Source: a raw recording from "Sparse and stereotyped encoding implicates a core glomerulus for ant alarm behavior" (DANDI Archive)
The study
The authors image the antennal lobe, the brain's first smell centre, in living ants given alarm pheromones, general odorants or paraffin oil (negative control). They ask how alarm pheromones are represented across glomeruli and how alike this is between individuals.

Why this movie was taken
It is one of many recordings, from the general odorant set; nobody chose it for what it shows. A 60-day-old adult worker received 48% 3-hexanone from 2.3 to 7.3 s. Olfactory sensory neurons express GCaMP6s (brighter when calcium rises); their axons end in the glomeruli. The right antennal lobe is shown, up lateral, right anterior, though the picture may be rotated or mirrored. Left: fluorescence, dim planes brightened. Right: rise over the first two volumes, black 0% or less to white +430%; falls are not shown, and movement or depth drift can cause speckle, patches or bright edges. Each of 40 frames (about 1.2 s apart, 0 to 47.18 s) is a maximum projection of 8 of 33 planes, 35-140 µm deep, so depth is lost and activity between planes may be missed. Sideways movement was corrected, bleaching was not. Pixels 0.385 µm.

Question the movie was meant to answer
Does calcium in the antennal lobe change around the 3-hexanone stimulus and, if so, where, when and for how long?

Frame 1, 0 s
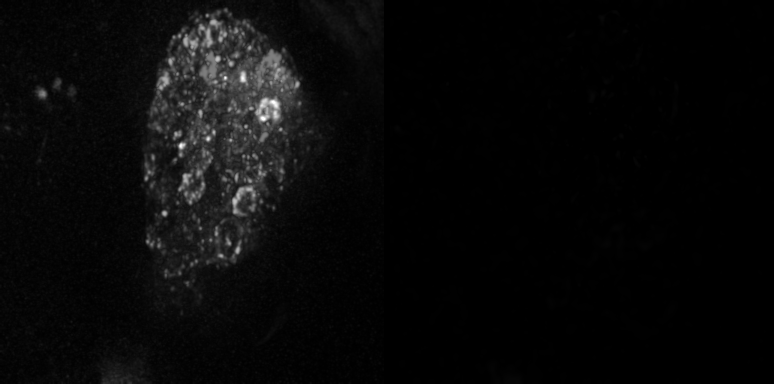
The antennal lobe is the ant brain's first smell centre. Each olfactory sensory neuron in the antenna usually relies on one main odorant receptor type, and in insects generally, axons sharing a receptor converge on the same glomerulus, where they synapse onto projection neurons and local interneurons. Clonal raider ants have about 500 glomeruli, so an odour can be encoded by which of many small units are active. GCaMP6s sits in the sensory neurons, so the signal reports calcium in their axons and terminals, the lobe's input, rather than the output of its projection neurons. 3-Hexanone should open receptor channels in neurons tuned to it, sending spikes that let calcium into their terminals; the experiment asks which glomeruli receive that input, and for how long.

Odour has not yet arrived, and the lobe is at rest. Sensory axons fill an oval neuropil with bright puncta, probably terminals and axon bundles, and a few glomeruli stand out as rings, suggesting that labelled axons are denser around their rims. This resting brightness reflects sensor abundance as well as calcium, so bright glomeruli need not be active. The rise map is almost empty, but this volume helps define the baseline, so that emptiness is partly built in and cannot exclude steady spontaneous firing.

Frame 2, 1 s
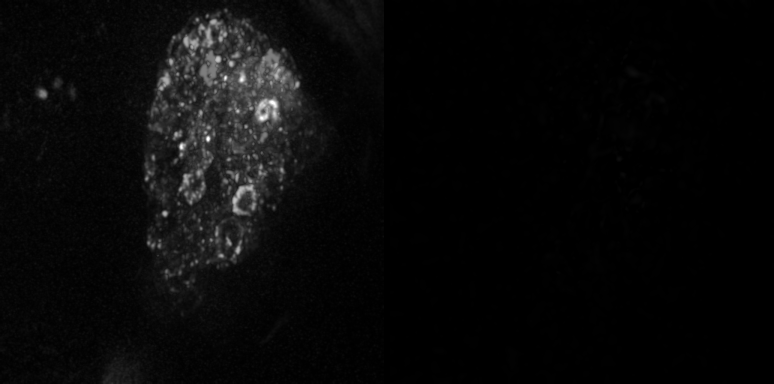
The antennal lobe is still at rest, with 3-hexanone more than a second away, and no glomerulus brightens as a whole. The ringed glomeruli and most puncta persist. One punctum in the lobe's interior is brighter, and the rims of two ringed glomeruli look sharper and more continuous. A spontaneous burst of spikes could lift calcium in a single axon or terminal, but rims changing outline fits a slight depth shift better, because it brings different parts of the same terminals into the sampled planes.

This volume completes the baseline, so the nearly empty rise map is again partly built in. The direct comparison is more useful: over about 1.2 s the sensory input shows only small, local differences, so an odour response should stand out as a larger rise filling a glomerulus and lasting several volumes.

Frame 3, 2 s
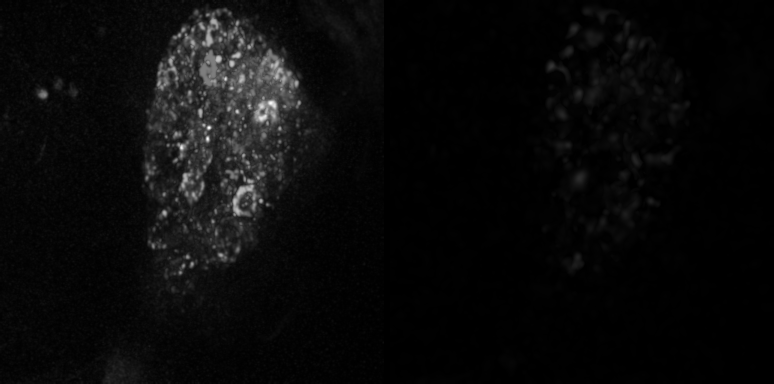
The lobe's tissue has probably shifted in depth just as 3-hexanone is due to arrive, and no glomerulus yet shows a clear odour response. The faint oval glomerulus nearest the lobe's narrow end has almost vanished, the bright ringed glomerulus beside it keeps its rim but gains puncta in its middle, and many other puncta have rearranged. The compact bright glomerulus dims by about a tenth. Calcium decay could dim a terminal, but it would not redraw so many outlines at once, so different parts of the same axons have probably entered the sampled planes. A muscle or gut movement, or a reaction to the onset of the odour, could move the brain this way.

The rise map now has weak spots and arcs scattered over the whole lobe, partly because this is the first volume outside the baseline. A few rounder patches in the interior could be terminals starting to take in calcium, since this volume falls close to odour onset. They would need to strengthen and hold their shape to count as a response.

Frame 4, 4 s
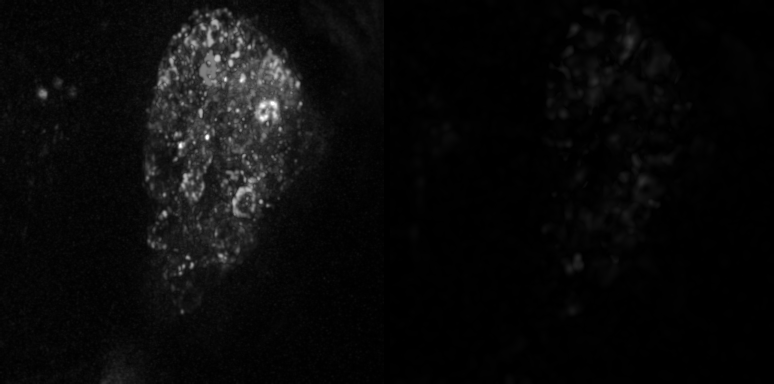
The glomeruli still show no clear odour response, although the 3-hexanone pulse began about a second ago, but the first hints of input may be appearing. Thin beaded fibres running alongside the lobe, outside its glomeruli, brighten slightly above their resting level. They are probably labelled sensory axons, and calcium entering with the first spikes could do this, though a depth shift could also bring such fibres into the sampled planes.

The rounder interior patch that might have been terminals taking in calcium has faded from the rise map instead of strengthening, which weakens that reading. Among the new faint patches, one beside the bright ringed glomerulus is the best candidate for a starting response, but it is no stronger than the speckle elsewhere. The compact bright glomerulus has a sharper, brighter rim yet is only back at its starting brightness. At the lobe's narrow end, puncta and a faint ring have come into view, which fits continued depth drift.

Odour must still travel to the antenna, and GCaMP6s takes time to brighten, so a response could be starting below detection. It could also lie in glomeruli between the sampled planes.

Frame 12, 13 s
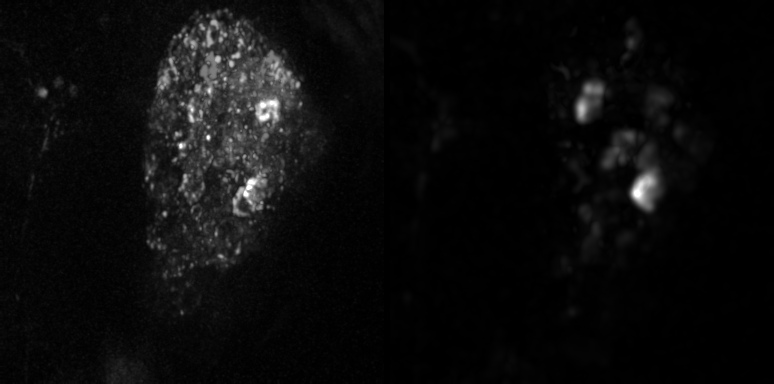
The sensory neurons have now delivered odour input to a set of glomeruli, and many terminals still hold raised calcium almost 6 s after the 3-hexanone pulse ended. The strongest unit, beside the bright ringed glomerulus, rises clearly by 5 s, other units follow by 6 s, and most peak at about 8 to 10 s, close to the end of the pulse. A two-lobed patch across the lobe is next strongest, perhaps two neighbours or units overlapping in depth. An interior cluster, a unit touching the strongest one and several faint patches rise less. The compact bright glomerulus also brightens, by about a third, so it probably receives input too; its bright resting level makes the fractional rise look small.

These patches keep their places from volume to volume, unlike the earlier speckle, so drift is a poor explanation. The faint patch beside the ring at 4 s may have been the response starting.

By 13 s the input is easing unequally. The touching unit has lost about half its rise, the two-lobed patch less than a third. Within the strongest unit, an arc next to the ring holds its level while the rest falls by about two fifths. Lingering concentrated odour, continued firing or slow calcium clearance, and GCaMP6s decay could all prolong the signal.

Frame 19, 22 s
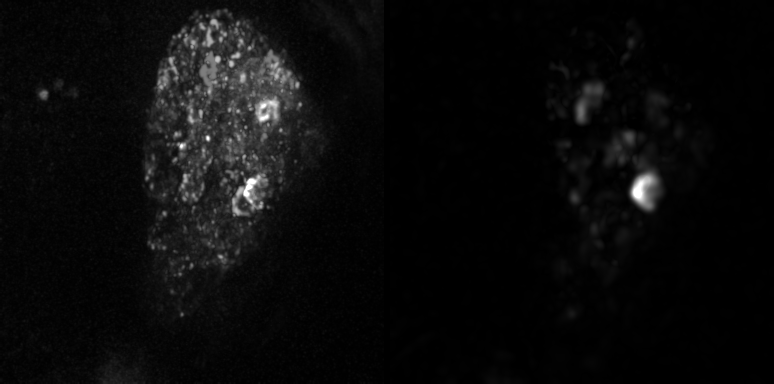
The sensory inputs now differ in how long they hold calcium, almost 15 s after 3-hexanone stopped. In the strongest unit, the arc of terminals next to the bright ringed glomerulus is slightly brighter than at 13 s, while the rest of the unit sits at about half its peak, giving a crescent. The two-lobed patch has dimmed step by step to less than half its peak, the unit touching the strongest one to about a quarter, and the interior cluster more modestly. The fibres outside the lobe are back at rest.

GCaMP6s decay alone should dim all terminals at similar rates, so it does not easily explain this split. Neurons feeding the arc may have a more sensitive receptor and still be firing to residual odour, or a receptor that shuts off slowly. In Drosophila, some odorants keep one receptor neuron firing for minutes after a half-second pulse, while others stop within seconds (PMC4735300). Slow calcium clearance or a nearly saturated sensor could also hold the arc up.

The rest of the unit has faded at about the pace of the two-lobed patch, so the crescent probably reflects real calcium decline more than a depth shift. Two glomeruli overlapping in the projection, one slow and one faster, could produce it.

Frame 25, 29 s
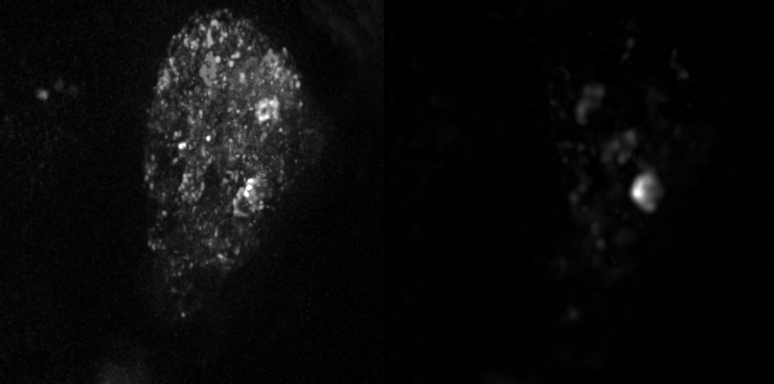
The arc of terminals beside the bright ringed glomerulus still holds most of its calcium almost 22 s after 3-hexanone ended, while the weaker inputs continue to decline. Both parts of the strongest unit stay nearly steady from 22 to 28 s, the arc near its highest level and the rest near half its peak. At 29 s both drop within one volume, the arc by about a fifth and the rest by about a third. A fall this abrupt in both parts is more likely a small depth shift than the start of recovery. The two-lobed patch dims further, whereas the interior cluster changes less, so the two now have similar rises.

The crescent has kept its shape since 22 s, so passing movement does not explain it. Terminals of one glomerulus may clear calcium unevenly, or a slow and a faster unit may overlap. A plateau this long is hard to explain by GCaMP6s decay alone. Continued receptor firing, slow calcium clearance or sensor saturation remains possible.

A thin curved rise appears near the lobe's broad end at 28 to 29 s, as the glomerular ring dims a little. This fits a small depth shift better than newly recruited input, since odour stopped long before.

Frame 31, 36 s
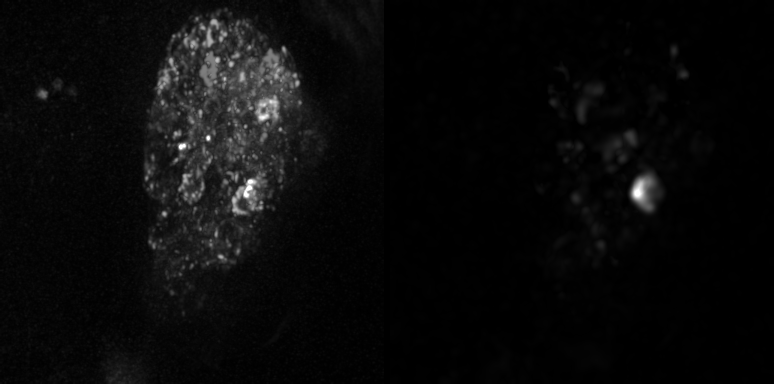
The arc in the strongest glomerulus still receives or retains a calcium signal almost 29 s after 3-hexanone ended. It varies between volumes but is no weaker at 36 s than at 29 s, so the drop at 29 s was not the start of a steady recovery there. The rest of the unit also varies, ends slightly lower and stays at about a third of its peak. The arc therefore outlasts its own neighbours, which fits continued firing or slow calcium clearance in one group of terminals; sensor saturation could still flatten the arc.

The two-lobed patch keeps declining in place and is now weaker than the interior cluster, whose terminals dim only a little. Inputs to the lobe therefore still recover at different rates.

The thin curved rise near the broad end persists and slightly strengthens, while a spot at the narrow end fades by 31 s, returns at 35 s and is gone again at 36 s. Because these distant structures do not change together, one shift of the whole lobe does not explain both. The curve could mark a lasting tilt or drift in depth, or late calcium in a few axons, and the spot a brief local change.

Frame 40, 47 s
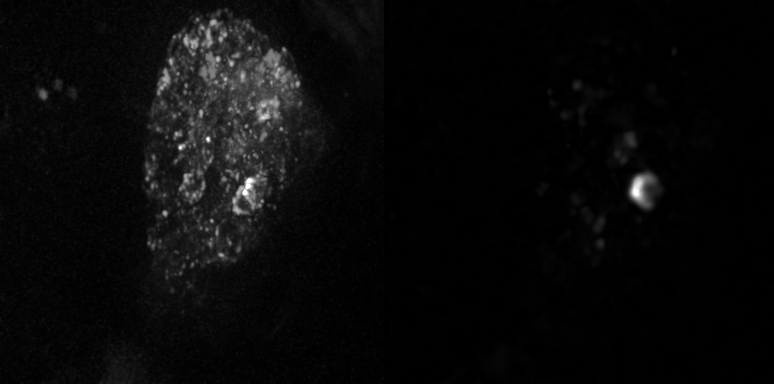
The two-lobed patch has almost returned to rest about 40 s after 3-hexanone ended, while the interior cluster keeps about a third of its peak and the arc in the strongest glomerulus is close to its level at 8 s. Calcium has mostly cleared from the first, only partly from the second and hardly from the third. Uncorrected bleaching may add slightly to the declines, but it cannot create the arc's persistence.

Away from the arc, the strongest unit continues the slow fade that began after 8 s, and its middle darkens most, leaving a rim. These terminals are probably recovering, although a depth shift may also expose an axon-poor core. The lobe's fine texture does change abruptly between 38 and 39 s, as much as at odour onset, and new specks appear around the remains of the two-lobed patch. The arc stays level through that shift, so its signal is probably real.

The compact bright glomerulus is now about a fifth dimmer than at rest, more than the lobe as a whole, which bleaching or drift could explain.

Overall, a few glomeruli responded strongly and others weakly, with recovery times differing between them. Continued firing and slow calcium clearance remain unresolved, and the longest response outlasts the recording.

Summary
Olfactory sensory neurons carry odour signals from the antenna into glomeruli, and GCaMP6s reports calcium in their terminals. At rest (0 to 2 s), terminals filled the lobe with puncta and a few rings, and differences between volumes mostly fitted depth shifts. 3-Hexanone then drove input to a set of glomeruli. The strongest unit, beside a bright ringed glomerulus, rose clearly by 5 s and peaked at about 8 s. A two-lobed patch, an interior cluster, a unit touching the strongest one and several faint patches followed from about 6 s. The compact bright glomerulus also brightened by about a third, and thin fibres outside the lobe brightened from about 4 s until about 17 s.

Recovery then split. The touching unit lost half its rise by 13 s and the two-lobed patch by about 19 s, while the cluster took over 30 s. Within the strongest unit, an arc of terminals next to the ring stayed near its 8 s level to the end, but the rest faded to about a quarter. Inputs thus differed in strength and persistence, probably through receptor sensitivity or shut-off, residual odour or calcium clearance.

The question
Yes: calcium rises about 2.5 s after 3-hexanone begins, in compact units that keep their place. The 5 to 8 s frames show the rise, and the 13, 29 and 47 s frames show unequal recovery. Weak units last several seconds, the two-lobed patch tens of seconds, and the arc more than 40 s.

The movie answers whether and where clearly for the sampled planes, but duration only partly, because the longest response outlasts it. In a propionic acid recording from the same ant, these units did not rise during the pulse or just after it, which argues against airflow or a shared solvent as the cause; a paraffin trial would settle this. Another 3-hexanone recording from this ant gave a much broader response, so this pattern is one instance, not the fixed map for the odour. Responses between planes, falls and very weak inputs may be missed.

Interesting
1. An arc of terminals holds its calcium for 40 s while the rest of the same unit fades at about the pace of the two-lobed patch. Two overlapping glomeruli or uneven clearance could explain it. I am confident of the difference, not its cause. Dense, fast volumes with a calcium-independent marker would separate them.

2. Persistence may not be a fixed property of the input. In the other 3-hexanone recording from this ant, the matching region rose about as much but fell to about a sixth of its peak by 47 s. Trial order, odour left on the antenna or a different imaging depth could matter; confidence is moderate. Antennal recordings of spikes across repeats and dilutions would test whether firing continues. In Drosophila, receptor shut-off alone can prolong firing for minutes (PMC4735300).

3. The compact bright glomerulus brightens by about a third, then falls about a fifth below rest by 47 s. The rise recurs in the other 3-hexanone recording and not with propionic acid, so it is probably odour input. The later fall could be presynaptic inhibition, but bleaching or drift is at least as likely, since it also dims with propionic acid. Paraffin trials, a map of falls and GABA receptor blockers would test this.

